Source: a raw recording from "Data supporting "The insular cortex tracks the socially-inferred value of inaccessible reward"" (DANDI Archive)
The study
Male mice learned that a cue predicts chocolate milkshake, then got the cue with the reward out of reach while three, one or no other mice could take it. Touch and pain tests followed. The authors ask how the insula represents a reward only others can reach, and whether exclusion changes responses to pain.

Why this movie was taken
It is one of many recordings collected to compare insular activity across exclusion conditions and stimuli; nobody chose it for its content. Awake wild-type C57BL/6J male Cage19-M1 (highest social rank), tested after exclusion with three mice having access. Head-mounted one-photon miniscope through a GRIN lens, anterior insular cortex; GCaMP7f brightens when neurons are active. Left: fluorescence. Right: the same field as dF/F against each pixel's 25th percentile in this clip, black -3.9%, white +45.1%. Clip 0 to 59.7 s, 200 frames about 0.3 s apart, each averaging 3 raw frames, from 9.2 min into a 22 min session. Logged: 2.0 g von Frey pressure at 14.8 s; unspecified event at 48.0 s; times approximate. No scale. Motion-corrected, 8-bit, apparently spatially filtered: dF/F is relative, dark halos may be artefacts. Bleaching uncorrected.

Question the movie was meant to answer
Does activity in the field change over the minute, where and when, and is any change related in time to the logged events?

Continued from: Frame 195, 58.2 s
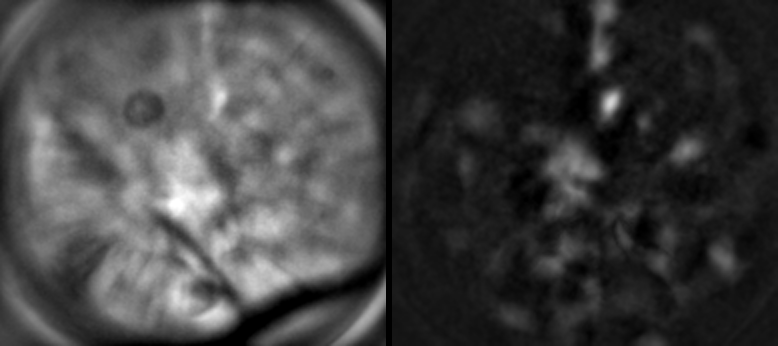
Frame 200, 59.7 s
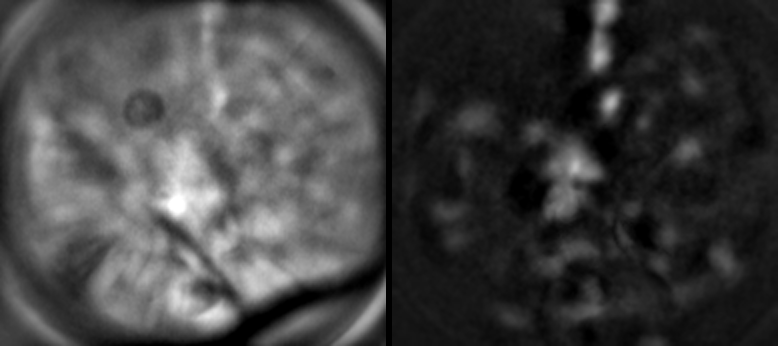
The diffuse rise inward of the thin vessel's inner end keeps building and begins to resolve into parts. A compact core stands out in its inner portion from about 59.1 s, reaching about 29% dF/F, while the portion nearer the vessel gains signal alongside a sharpening bright spot in raw fluorescence. This favours several neurons firing within blurred neuropil, although refocusing could also sharpen them.

The far-edge streak strengthens as two bead-like lobes, clearly separated from the still-fading former leader, so separate cells now look likelier than a process, with displacement still possible given the dark flanks. The early neighbour across the field loses calcium after its renewed bout, while faint sources emerge on both sides of the field, perhaps from shared arousal or slight movement.

Across the minute, the insula shows local bouts that rise over seconds and usually fade more slowly, recruiting changing cells, with no burst of sources after either logged event. A uniform field-wide rise would have been filtered out and cannot be excluded. Nor can one touch exclude a small response hidden in this turnover, or show an effect of exclusion.

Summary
Anterior insular neurons fire in bouts, and calcium entering with their spikes brightens GCaMP7f. Over this minute, a changing subset of neurons or small clusters was active while most of the field stayed quiet. Sources near the thin vessel were active at 0 s. One at the vessel's inner end gained calcium from 1.8 s to about 7 s, and neighbours across the field rose and fell at different times from 2.4 to 26 s. The area above 12% dF/F fell from about 3% of the field at 12.9 s to 0.7% at 24.6 s, when one source at the vessel's inner end dominated (climbing from 17 to 26 s).

Activity then appeared at a mid-field source (30 to 33 s) and a group near the vessel (31 to 38 s), spread most widely near 39 s (3.3% of the field), and passed to two successive leaders beyond mid-field (41 to 48 s and 50 to 55 s). It ended in a broader rise beside the vessel (55.5 to 59.7 s). Most sources rose over 2 to 5 s and then took typically 5 to 9 s to fall by half. In other work GCaMP7f falls by half in about 0.3 s after a stimulus (PMC10060165), so firing probably tapered, or calcium cleared slowly. Registered tissue shifted very little, too little for the larger changes, but refocusing, filtering halos and local displacement may have shaped some edge streaks and dark patches.

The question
Partly. Activity clearly changes throughout, in local, shifting places: compare 0.0, 15.3, 24.6, 39.3 and 58.5 s. A relation to the logged events is not shown. Around the 14.8 s touch, a mid-field source began near 13.8 s, before the log. One of the close pair started a new bout about 1 s after it, and a vessel-side source about 2 s after it, so these are the best-timed candidates. But the average rise across sources in the 2 s after the log was ordinary for this clip (40th percentile), and low after 48.0 s (6th percentile). The clearest rise around 48.0 s, beside the vessel's outer stretch, began near 47.4 s, and peripheral rises began near 44.4 s. A uniform field-wide response cannot be judged, because filtering holds the field's mean brightness constant. One touch, approximate times and no behavioural record cannot exclude a small response, and this single condition cannot show an effect of exclusion.

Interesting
1. Activity moves between sources in seconds-long bouts. Two neighbours across the field looked opposed at 7 to 22 s, but their rises overlapped near 10 to 11 s, they faded together by 26 s, a third source joined them, and one was active again at 57 s. Slow fading makes independent bouts look like handovers. Brief shared drive, local inhibition or independent firing could explain this. I am confident of the turnover, not of its cause. Extracting cells and comparing their correlations with time-shuffled traces, alongside video of behaviour, would test it.

2. A thin line from the leader beyond mid-field brightened, faded and returned with it (43 to 47 s), tracking its signal closely (correlation 0.88) at only 2 to 3% dF/F, perhaps a dendrite filling with calcium as the neuron fired. Confidence is moderate, as filtering or scattered light could draw such a line. Two-photon imaging of sparsely labelled neurons, and reanalysis of unfiltered data, would test it.

3. Scattered peripheral sources rose almost together from about 44.4 to 46 s, alongside a leader's second bout and without movement of the lens rim, and a diffuse rise built beside the vessel from 55.5 s. Either could reflect arousal or movement recruiting many neurons or neuropil. Confidence is low to moderate. Pupil, face and motion recording with a calcium-independent reference channel would separate activity from displacement.

